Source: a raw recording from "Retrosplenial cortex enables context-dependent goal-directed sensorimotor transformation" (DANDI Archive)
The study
Thirsty head-fixed mice learn to lick for water within 1 s of a 3 ms deflection of one whisker, rewarded only in one of two background noises alternating every 20 trials. Licking after a 10 ms tone is always rewarded. The authors ask how context changes the flow of cortical activity from sensation to movement.

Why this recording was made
It is one of many, from calcium-indicator mice and calcium-insensitive controls; it was not chosen for what it shows. Awake mouse PB174, left dorsal cortex, widefield through the cleared skull; single cells are not resolved. jRGECO1a (line inferred): brighter means more population calcium, but blood volume also alters brightness. One dF/F panel, -3.5% (black) to +7.4% (white), relative to each pixel's 25th percentile; no haemodynamic, motion or bleaching correction. Anterior right, lateral up, midline along the bottom. 200 frames, 0.15 s each (15 raw frames averaged), 0-29.85 s; 27.8 µm pixels before 2x enlargement. Events: whisker deflections in brown noise (rewarded) at 2.9 and 11.7 s, first licks ~3.3 and ~12.0 s, water; no-stimulus trial in pink noise (whisker not rewarded) at 21.6 s, no lick response; tone at 29.0 s, first lick ~29.4 s, water. Other movements are unlisted.

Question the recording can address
Does cortical fluorescence change around stimuli, licks or the no-stimulus trial, where and when?

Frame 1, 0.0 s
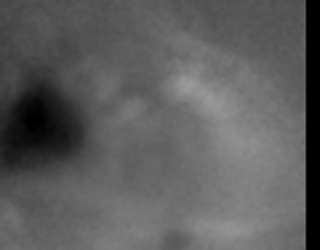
The left dorsal cortex of this awake mouse is a sheet of linked areas: visual cortex toward the back, somatosensory cortex, including the whisker barrel field, more laterally, and motor and frontal areas toward the front. In other work, a whisker deflection reaches the barrel cortex through brainstem and thalamus within tens of milliseconds, and activity then spreads to whisker motor cortex and, when the mouse licks, to frontal and tongue-jaw motor areas. The experiment asks how the background noise, which tells the mouse whether a whisker touch pays, changes that flow. jRGECO1a reports pooled calcium from many neurons, including their processes, so each 0.15 s frame cannot order the earliest steps.

Nearly 3 s before the first deflection, the cortex is already uneven. A sharply bounded posterior territory, probably mostly visual cortex, sits well below its own usual low level, while most other cortex lies near or slightly above its own. An oblique central-to-anterior band, perhaps along the sensory-motor border, is modestly raised, as is a medial frontal strip. The posterior dip could mean reduced population activity, for instance with a change in arousal, but greater blood volume absorbing light could also contribute. No listed event explains this pattern, so it is ongoing state against which responses must be judged.

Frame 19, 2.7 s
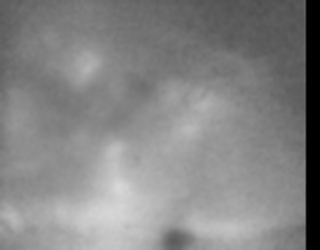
The cortex keeps generating activity of its own before any listed stimulus, in episodes lasting a few tenths of a second to about a second. Limb-trunk, retrosplenial and frontal cortex rise together at 0.2 s and have fallen by 0.5 s, while the depressed visual territory refills within about 0.3 s. Recovery this fast favours a brief lull in population firing over blood volume, whose surface signal in mouse barrel cortex takes about a second to start rising after whisker stimulation (PMC7495356).

A posterolateral patch, probably auditory cortex, then lights within one frame at 1.1 s, peaks at 1.2 s and fades by about 2 s, with no listed tone. Raised activity in the probable barrel field shifts forward into anterior somatosensory cortex through 2.3 s. By 2.6 s these episodes have ended. At 2.7 s most of the cortex lifts in a single frame, most of all the posterior medial strip, probably retrosplenial cortex, with a limb reaching laterally toward parietal or trunk cortex.

This precedes the 2.9 s deflection, so the whisker did not evoke it; arousal or unlisted movement may have. The coming response will therefore land on an already rising baseline.

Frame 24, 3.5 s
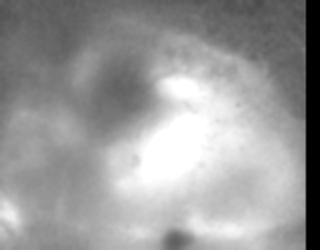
The cortex shifts from posterior activity to a strong, widespread sensory-motor and frontal response around the whisker touch and lick. At 2.9 s visual cortex and the central, probably limb-trunk, territory surge together. That frame straddles the deflection and follows an existing rise, so I would not call this whisker-evoked. At 3.0 s, as both weaken, a small focus peaks lateral to visual cortex and no longer stands out by 3.1 s, a good candidate for the deflected whisker's barrel column. In other work a whisker deflection evokes two foci, in primary and secondary whisker cortex (PMC8285666). A broader patch near probable secondary whisker cortex is indeed raised here, but it was already up at 2.7 s, so its share of the touch response is uncertain.

From 3.1 s a lateral focus, probably face-mouth cortex, and an oblique central strip, probably limb sensory-motor cortex, climb, passing the display ceiling from 3.3 s, while frontal cortex rises more diffusely. This starts before the first lick at about 3.3 s, consistent with lick preparation, early jaw movement or body movement. Meanwhile the probable barrel field sinks below its surroundings, perhaps through suppression, though blood volume could contribute. Sharpened vessel and edge texture suggests brain movement, but that hardly explains such large, smooth rises.

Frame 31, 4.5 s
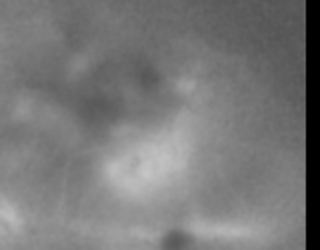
The sensory-motor response winds down region by region rather than as one fading wave. Frontal cortex and the anterior part of the central strip fall first, from 3.6 s. The probable face-mouth focus stays strong until 3.9 s and drops faster by 4.2 s, as expected if tongue and jaw input lasts through early drinking and then eases, though later licks are unlisted.

The posteromedial end of the strip, probably hindlimb-trunk cortex, brightens again between 3.9 and 4.2 s while its neighbours dim. Slow indicator decay cannot produce a second rise, so this is probably fresh activity, perhaps from a posture or limb movement. It too is fading by 4.5 s. Two small foci also stand out for a few tenths of a second, one within visual cortex and one lateral to it, near probable secondary whisker and auditory cortex. Their cause is unknown.

The probable barrel field stays dark as its surroundings fall, but near its own low reference level, so active suppression is not established.

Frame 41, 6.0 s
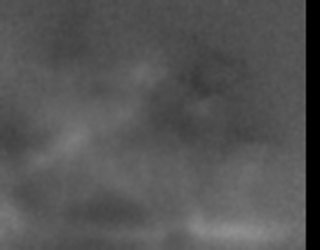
The cortex completes its return from the touch-and-lick response, then visual cortex briefly shuts down on its own. The central, probably limb-trunk, territory fades by 5.0 s, partly rebounds at 5.1 s together with retrosplenial and medial frontal cortex, and is near baseline by 6.0 s. Small foci flicker in and around the probable barrel field as its dark patch fills in. At 5.7 to 5.9 s they form a row from the barrel field to the lingering face-mouth focus, which goes out by 6.0 s. Whisking and the end of drinking could contribute, though later licks are unlisted.

The new event is a deep, rounded dip within probable visual cortex. It is barely hinted at by 5.3 s, deep at 5.6 s, shrinking at 5.7 s and mostly gone by 6.0 s. Blood volume usually changes more slowly, so a synchronous pause in local firing is likelier, perhaps as arousal drops or the eyes move. It resembles the opening posterior dip, suggesting a recurring local state; no listed event accompanies it.

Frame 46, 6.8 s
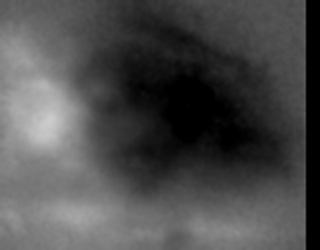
The cortex now splits into two opposed states: visual cortex switches on while sensory-motor and much of lateral frontal cortex falls quiet. Both changes become clear by 6.3 s. Probable visual cortex, recovered from its brief lull, brightens steeply to 6.6 s, then levels off with a sharp anterior border; probable retrosplenial cortex rises more weakly.

The suppression begins broadly in central and anterior cortex, engulfs a few small, short-lived foci, and passes the display floor by 6.8 s. Because it falls well below its own usual low level, this is more than the end of the lick response; ongoing firing has probably paused too. The pattern roughly reverses the opening one.

No listed event explains it. Stillness after drinking, perhaps with a visual or arousal change, is possible, though behaviour is not shown. The speed and opposite signs favour firing over blood volume alone, but a vessel-like dark line laterally suggests blood or motion contributes.

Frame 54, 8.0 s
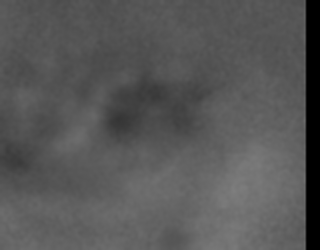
The opposed state collapses within about half a second: sensory-motor cortex resumes activity while visual cortex quiets. First the suppression deepens, and at 6.9 s most central and lateral frontal cortex lies below the display floor, so its true depth is unknown. Recovery runs from medial and anterior to lateral: frontal cortex is back near its reference by 7.2 s, limb-trunk cortex only at 7.4 s. That leaves a dark core in lateral somatosensory cortex, probably including part of the barrel field, that shrinks through 7.7 s. Recovery this fast strengthens the case for a synchronous pause in firing; blood volume rarely reverses so quickly, though it may shade the slower remnant.

Probable visual cortex is already dimming at 6.9 s and loses its sharp focus by 7.2 s, as calcium clears after firing drops. At 7.5 s a small focus lights up on the posterior edge of the quiet core and is gone by 7.8 s. It sits where the focus flared with the 2.9 s deflection, so this part of barrel cortex can also fire without a listed touch, perhaps with a whisker twitch.

By 8.0 s only weak patchy dips remain. No listed event marks the switch, so it is probably an internal state change or unlisted movement.

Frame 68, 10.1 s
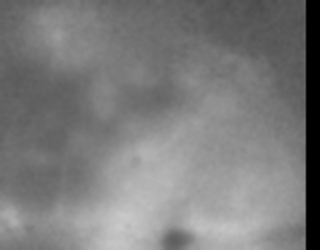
The cortex passes from a small barrel burst through two broad medial rises, again without a listed event. As the quiet lateral core breaks up, a focus lights inside the probable barrel field at 8.1 s and fades by 8.4 s. At 8.4 s probable limb-trunk, retrosplenial and medial frontal cortex rise together to 3 to 4% above their reference. Within 0.3 s this broad rise has contracted to a compact burst in probable hindlimb-trunk cortex, which dims by 9.0 s. It lights again at 9.3 s, wider and stretched forward, for about one frame. The second rise means renewed firing, perhaps from repeated twitches or posture shifts. Other foci change from frame to frame around the barrel field, and visual cortex brightens and fades around 9.6 s, so no single travelling wave is evident.

At 10.1 s probable retrosplenial, limb-trunk and medial frontal cortex rise together again, within one frame, while visual cortex and part of the barrel field lag. The repeat suggests that these medial areas share a drive. Blood volume rarely changes that fast, so movement or arousal is likelier. The rise begins 1.6 s before the next deflection, echoing the uneven baseline before the first.

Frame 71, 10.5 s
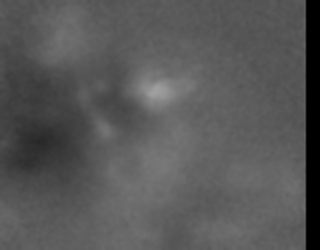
The broad rise is brief. It peaks in probable limb-trunk cortex at 10.2 s, then collapses nearly everywhere by 10.4 s while visual cortex drops furthest, to well below its usual low level. Widespread neurons have probably cut their firing together, with the deepest pause in visual cortex, perhaps as a movement or aroused moment ends. A fall this large in 0.15 s is quick even for jRGECO1a clearance, so uncorrected motion or light change may add to it. The visual dip is already partly refilling at 10.5 s, repeating the short lulls near 0 and 5.6 s.

As the rest quiets, a compact focus lights up at 10.5 s in the probable barrel field, where a dark patch sat at 10.1 s, with a weaker focus toward visual cortex. No deflection is due until 11.7 s, so this is spontaneous or driven by whisking or self-touch. It lies roughly 0.7 mm in front of the 3.0 s touch focus, so a different part of lateral somatosensory cortex is active. The 10.1 s rise does not carry forward as baseline to the next deflection.

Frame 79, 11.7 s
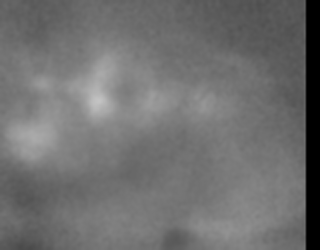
The cortex enters the second touch already active, then probably responds to the deflection itself. Activity in the probable barrel field spreads from the 10.5 s focus into an oblique arc by 10.9 s. By 11.1 s its peak lies in more anterior somatosensory cortex and its starting site has faded. This shift over several tenths of a second suggests successive recruitment of neighbouring populations, perhaps during whisking or limb movement.

Meanwhile visual cortex rebounds from its lull and brightens to 11.6 s. Probable retrosplenial cortex dips at 11.1 to 11.4 s, then recovers, so neighbouring areas can switch in opposite directions.

At 11.7 s, the deflection frame, a new focus flares anterolateral to visual cortex, behind the 10.5 s site and at the place that lit at 3.0 s, as much of the cortex lifts mildly. A limb reaches laterally toward probable secondary whisker cortex, as expected if touch drives both whisker areas, as in other work (PMC8285666). The timing, before the first lick at about 12.0 s, and the shared site favour a whisker-evoked response. The same site also fired without a listed touch at 7.5 s, so one trial is not proof.

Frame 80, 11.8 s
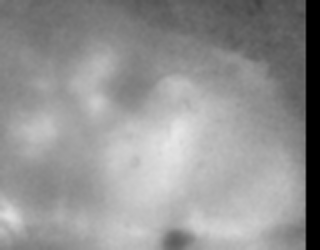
Activity spreads from the probable whisker areas to a broad sensory-motor and frontal response within one frame. The oblique central strip, probably limb sensory-motor cortex and quiet at 11.7 s, rises most, along with medial and anterior frontal cortex and a rounded patch in probable face-mouth cortex. The barrel focus grows little more and stands out less against its rising surroundings, as expected after a 3 ms touch, while the lateral limb near secondary whisker cortex is still rising. The cortex just in front of it stays dark and is left out of the rise.

This repeats the order after the first deflection, which strengthens the touch-evoked reading of both foci. The rise also precedes the first lick at about 12.0 s, so tongue contact or water cannot have started it. Lick preparation is likely, but early jaw or body movement would look similar; in other work much of the widespread activation before a lick follows preparatory movement (PMC8285666).

Blood volume is too slow to explain this jump, but brain movement is not. Sharper vessel spots and a streaked posteromedial edge suggest that some occurred, so I would not read that bright corner as retrosplenial firing.

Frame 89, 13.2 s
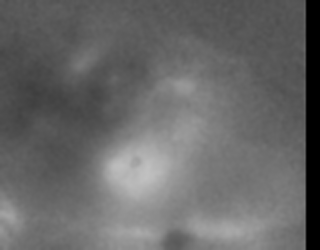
The cortex narrows from a broad touch-and-lick response to two body-part territories, then hands over from one to the other. At 12.0 s, around the first lick, a compact focus sharpens in probable face-mouth cortex as the central strip peaks, while the barrel focus has nearly gone. Frontal and central cortex fade by 12.3 s, but the face-mouth focus persists to 12.8 s, as expected if tongue and jaw input continues through drinking, and drops at 12.9 s.

Probable hindlimb-trunk cortex dims, then brightens again from 12.6 to 13.1 s and is fading by 13.2 s. The first rewarded trial showed much the same sequence, so this second rise is probably linked to consumption, perhaps a posture shift, rather than a chance twitch.

Visual and surrounding posterior cortex sinks gradually below its usual low level until 12.9 s. Reduced firing is possible, but this slower, delayed fall also fits increased blood volume. A small focus persists lateral to it, near probable secondary whisker and auditory cortex, where one also stood out at 4.2 s, so it too may accompany consumption.

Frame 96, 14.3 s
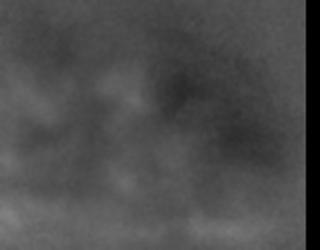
The cortex lets the consumption-linked activity run down, while a fast lull passes through visual cortex and a new quiet state begins farther forward. Probable hindlimb-trunk cortex dims steadily from 13.2 to 13.8 s, leaving only a faint remnant, as expected if firing falls and calcium clears.

Probable visual cortex drops abruptly at 13.5 s, shrinks toward its posterior edge at 13.8 s and has refilled by 14.1 s. Smaller medial dips at 13.3 and 13.8 s, probably retrosplenial, are equally brief. This speed favours synchronous pauses in firing, on top of the slower fall for which blood volume remained possible.

As the lull ends, a patchy arc of activity appears in or beside the probable barrel field at 14.0 to 14.1 s, perhaps from whisking. Lateral frontal and anterior somatosensory cortex then darken just ahead of it, more deeply by 14.3 s. A visual lull also preceded sensory-motor quieting by about 0.7 s after the first reward, so the pair may mark a recurring post-drinking transition, though two trials cannot establish that.

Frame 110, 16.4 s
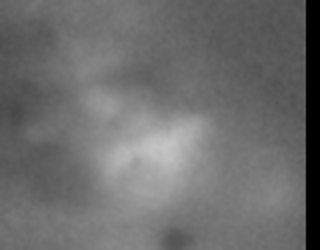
The cortex repeats the post-drinking pause: central, lateral somatosensory and lateral frontal cortex drops below its usual low level together, then restarts within about half a second. The suppression is deepest and widest at 14.6 to 14.7 s, though an island in the probable barrel field stays active inside it. Medial frontal and retrosplenial cortex rebound first, at 14.9 s. By 15.0 s the pause has contracted to a lateral core with an anterior limb, and it is nearly gone by 15.3 s. A small focus lights on the core's posterior edge at 15.0 to 15.2 s, at the same touch-focus site as at 7.5 s. This second, similar sequence favours a recurring state of paused firing, probably during quiet after consumption, although visual cortex brightens far less this time.

Local bursts then return, including one at 16.1 s where the quiet core had been, in or near the barrel field. By 16.4 s it has faded and probable limb-trunk cortex rises strongly and broadly, too fast for blood volume alone; an unlisted movement or arousal is likely. A deep posterior visual dip at 16.1 s precedes this rise, so visual lulls do not specifically announce sensory-motor quieting, as I suggested earlier.

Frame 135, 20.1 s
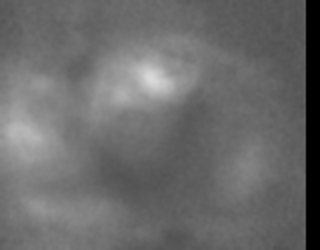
Limb-trunk cortex fires once more, and then the lateral sensory areas take over. The 16.4 s rise is mostly gone by 17.0 s, but the same territory flares again at 17.1 s, as strongly as before, and fades by 17.6 s. Two short bursts 0.7 s apart fit repeated movement or arousal better than one slow decay. A rounded posterolateral territory, probably auditory cortex, then switches on within one frame at 18.2 s, peaks by 18.5 s and declines through 19.5 s to near baseline at 20.0 s. The background must change from brown to pink noise somewhere between the 11.7 and 21.6 s trials, so this may be an adapting response to the switch. Its time is unlisted, though, and the same region lit at 1.2 s without a listed tone.

In and around the probable barrel field, foci change place from 17.6 s, then a much stronger one flares at 20.1 s in its anterior part while limb-trunk cortex stays low. A small frontal patch is raised with it, probably anterolateral motor cortex, which in other work holds lick plans; no lick response is listed, so its role here is unclear. No deflection occurs, so whisking or spontaneous firing is likely. Visual cortex, dark at 17.6 s and partly so at 19.5 s, has also brightened.

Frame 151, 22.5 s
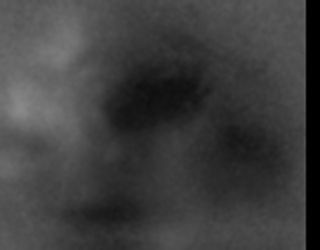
The cortex is already rising when the no-stimulus trial begins, then sensory and frontal areas fall quiet together. The barrel burst weakens by 20.6 s and its site is dark by 20.9 s, while visual cortex brightens to a peak at 21.0 s and fades by 21.5 s; retrosplenial cortex rises with it from 20.7 s.

Probable limb-trunk cortex lifts at 21.5 s, one frame before the listed trial time, peaks at 21.6 s and fades by 22.1 s, so the trial did not start it. In the 21.6 s frame a small focus also lights where the touch foci did, although no whisker was deflected, and it has halved a frame later. That look-alike, perhaps from whisking or spontaneous firing, shows how little a single barrel focus can prove. The face-mouth focus and the broad frontal surge of the rewarded trials do not appear, as expected without licking.

By 22.5 s the barrel region, a lateral frontal patch in probable tongue-jaw and anterolateral motor cortex, and probable retrosplenial cortex have dropped deeply within 0.4 s, favouring a firing pause over blood volume alone. With no listed drinking beforehand, this weakens my earlier idea that such pauses are specifically post-consumption.

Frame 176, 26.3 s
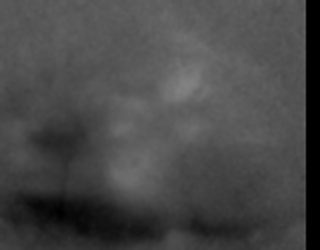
With no listed stimulus or lick after the no-stimulus trial, the cortex keeps cycling through regional pauses and restarts. Barrel cortex leaves the joint pause first: a focus appears at 22.7 s and flares at 23.0 s beside a bright retrosplenial strip, while frontal and limb-trunk cortex are still low. Both have faded by 23.3 s. Retrosplenial cortex then falls deeply by 23.7 s as an oblique band from anterior somatosensory toward lateral frontal cortex rises, and the barrel field pauses again at 23.9 s.

Probable visual cortex sinks past the display floor by 24.3 s, then begins to switch: near its reference at 24.8 s, at the floor at 24.9 s, active from 25.1 s. Swings of about 4% between successive frames stay almost within visual and neighbouring medial cortex. In other work these areas show bouts near 5 Hz (PMC12894671), but 0.15 s frames cannot give the true rate. As visual cortex activates, the oblique band goes dark, resembling the opposed states near 6.8 s, now without listed drinking. It is probably a recurring internal pattern, perhaps tied to arousal.

By 26.3 s a small dip replaces the visual focus of 25.6 s, while anterior somatosensory and limb-trunk cortex are mildly raised. Retrosplenial cortex is deeply low again, but the strip runs close to large midline vessels, so blood or motion may deepen it.

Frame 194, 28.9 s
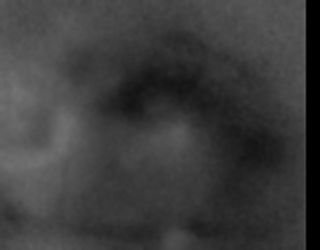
Just before the tone, visual cortex switches quickly between silence and recovery, and sensory-motor cortex then falls quiet. A burst in anterior somatosensory cortex, joined by the barrel field at 26.6 s, ends when nearly the whole cortex dips at 26.9 s. Through 27.9 s probable visual cortex drops to or near the display floor at 26.9, 27.2, 27.5 and 27.9 s and refills between, close to its reference at 27.3 and 27.6 s. Retrosplenial cortex follows in part, as a bright strip at 27.6 s. Swings this fast, largely confined to these areas, are not blood volume. They repeat the switching of 24.6 to 25.1 s and suggest a rhythmic state, perhaps of quiet wakefulness, whose true rate these frames cannot resolve.

Meanwhile activity rings the barrel field from 27.2 to 27.6 s, then narrows to one strong lateral somatosensory focus at 27.9 to 28.1 s, gone by 28.5 s as a pause opens just behind it. By 28.9 s that pause arcs from the barrel region into lateral frontal cortex, while visual cortex is faintly raised around a dimmer core. This began before the tone, so the coming response starts from suppressed sensory-motor cortex.

A posterolateral patch, near probable auditory cortex, also lights at 28.1 to 28.5 s without a listed sound, weakening my noise-switch reading.

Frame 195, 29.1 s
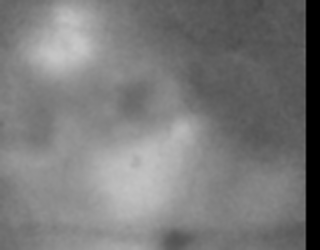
The cortex answers the tone: a rounded posterolateral territory, near baseline at 28.9 s, lights strongly within one frame. Its timing and place fit auditory cortex driven through the thalamus, and support my earlier naming of this region, though its unprompted patches mean one trial is not proof.

Probable limb-trunk cortex rises almost as strongly and broadly in the same frame, ending in a small anterolateral peak, and medial frontal cortex lifts more mildly. The first lick comes at about 29.4 s, so tongue contact and water cannot be the cause; lick preparation, arousal or a body movement is likelier. This limb-trunk rise accompanied both whisker trials too, so it is probably not specific to the sense used.

The sensory-motor pause lifts at once, but probable barrel cortex remains a dim island without the touch-trial focus, and lateral frontal cortex returns only to about baseline. Face-mouth cortex shows no distinct focus yet. The uniform component of so fast a lift could include motion or light change, but the sharply local auditory peak is hard to explain that way.

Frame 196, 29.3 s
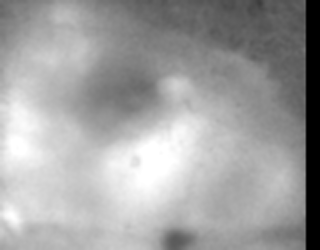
The cortex passes from hearing the tone to a broad response as the first lick nears. Probable auditory cortex stops climbing and blurs into its rising surroundings, as expected if a 10 ms tone gives only a brief drive whose calcium is still clearing. Probable limb-trunk cortex now exceeds the display ceiling, frontal cortex rises widely, and a small focus appears in probable face-mouth cortex. As this frame ends close to the first lick (about 29.4 s), lick preparation or early jaw movement is likelier than water. Much the same sequence followed both whisker touches, so this later stage is probably shared between the senses.

Posterior visual cortex, dimmest posteriorly a frame ago, also flares, unlike after the second touch. Sound-triggered movement or arousal drives visual cortex in other work and may do so here. Brain movement could supply part of it, because a calcium-insensitive mouse of this study also brightens posteriorly by several per cent around a lick. The bright posteromedial streak probably has the same origin. Probable barrel cortex remains dim over a wider area yet stays above its own low reference, so it is left out rather than silenced.

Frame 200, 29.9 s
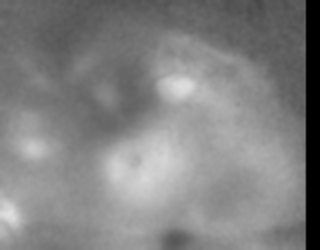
The cortex narrows from a shared response to the body parts now in use, with activity handed from limb-trunk toward mouth cortex. The probable face-mouth focus, just emerging at 29.3 s, strengthens through the first lick (about 29.4 s), peaks at 29.6 s and is still strong at 29.9 s, as expected once tongue contact, water and jaw movement add sensory input to lick preparation. Lateral frontal cortex lifts with it and fades slowly, perhaps from tongue-jaw motor activity, while medial frontal cortex stays dimmer.

Probable limb-trunk cortex, past the display ceiling to 29.4 s, then declines, and auditory cortex fades without a second rise, consistent with a brief tone drive. Visual cortex falls quickly to one small focus, so its flare was transient. A faint spot emerges within the still-dim barrel region by 29.9 s, perhaps from whisking.

This lick stage resembles both touch trials, supporting a largely shared response after different sensory starts. The recording ends too early to test for the later hindlimb-trunk rebound.

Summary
The dorsal cortex works as linked sensory and motor areas whose own changing state meets each incoming stimulus. Regions rose and paused throughout the movie. Visual cortex was low at 0.0 s; by 6.8 s it was active while sensory-motor cortex had dropped below its usual low level, and the pattern collapsed by 8.0 s. Quiet sensory-motor states recurred near 14.6, 22.5 and 28.9 s. Limb-trunk cortex also rose without a listed event at 8.4, 10.1, 16.4 and 17.1 s.

Three listed stimuli ended in similar responses. Probable barrel foci appeared at the same site at 3.0 and 11.7 s, with the whisker deflections, the second reaching toward secondary whisker cortex, and a probable auditory patch at 29.1 s, with the tone. Limb-trunk and frontal cortex rose broadly before or near the first licks (about 3.3, 12.0 and 29.4 s), from 3.1 s, at 11.8 s and from 29.1 s, although in the first trial a wide rise had begun at 2.7 s, before the touch. Probable face-mouth cortex stayed active longer, as expected if licking and drinking supply tongue and jaw input. Probable hindlimb-trunk cortex rose again at 3.9 to 4.2 s and 12.6 to 13.1 s, perhaps with posture; the recording ends too early to check this after the tone.

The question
Partly. Fluorescence clearly changes around both whisker deflections and the tone. Local foci at 3.0, 11.7 and 29.1 s fit touch and hearing, and the broad sensory-motor and frontal rise at 3.1, 11.8 and 29.1 to 29.3 s starts before the listed first licks. Face-mouth activity outlasts it (3.9, 12.8, 29.9 s). Around the no-stimulus trial, a mild limb-trunk rise begins at 21.5 s, before the trial, and a joint drop by 22.5 s need not be caused by it. Proof of cause is out of reach: the touch site also lit at 7.5, 15.0 and 21.6 s, and the auditory region at 1.2 and 18.2 s, without a listed stimulus. Another recording of this mouse shows a focus at the same barrel site after touch, which supports the reading. Motion and blood are uncorrected. In a calcium-insensitive mouse of the study, a lick trial shifted fluorescence by several per cent within 0.3 s, up posteriorly and down frontally, in smooth gradients without compact foci; speed alone therefore rules out blood better than movement. Context cannot be tested: no whisker deflection was given in pink noise, and stimulus, licking and reward always occurred together.

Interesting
1. Visual and sensory-motor cortex take opposite states at 6.8, 25.1 and 28.9 s, clearest at 6.8 s, with or without recent drinking. This could be an arousal-linked switch between networks. It is episodic, since over the whole movie the two are not negatively correlated, and its cause is uncertain. Pupil, face and body video, haemodynamic correction and the calcium-insensitive controls would separate state, movement and blood.

2. Cortex just in front of the barrel focus stays dim while its surroundings rise (11.8, 29.3 and 29.9 s). Inhibition could spare non-stimulated whisker territory during licking, but it stays near or above its own low reference, so it may simply not be recruited. Confidence is low. Whisker mapping and recordings from inhibitory and excitatory cells would test this.

3. Visual cortex, with weaker retrosplenial involvement, flips between silence and recovery on successive frames at 24.6 to 25.1 s and 26.9 to 27.9 s, by up to about 4% and with little change elsewhere. Bouts near 5 Hz occur in these two areas in awake mice (PMC12894671), so a rhythmic thalamocortical state is a reasonable guess. Confidence is high for the alternation, low for its rate, which 0.15 s frames cannot resolve, and for its mechanism. The raw 10 ms frames with pupil video and local field recordings would test it.

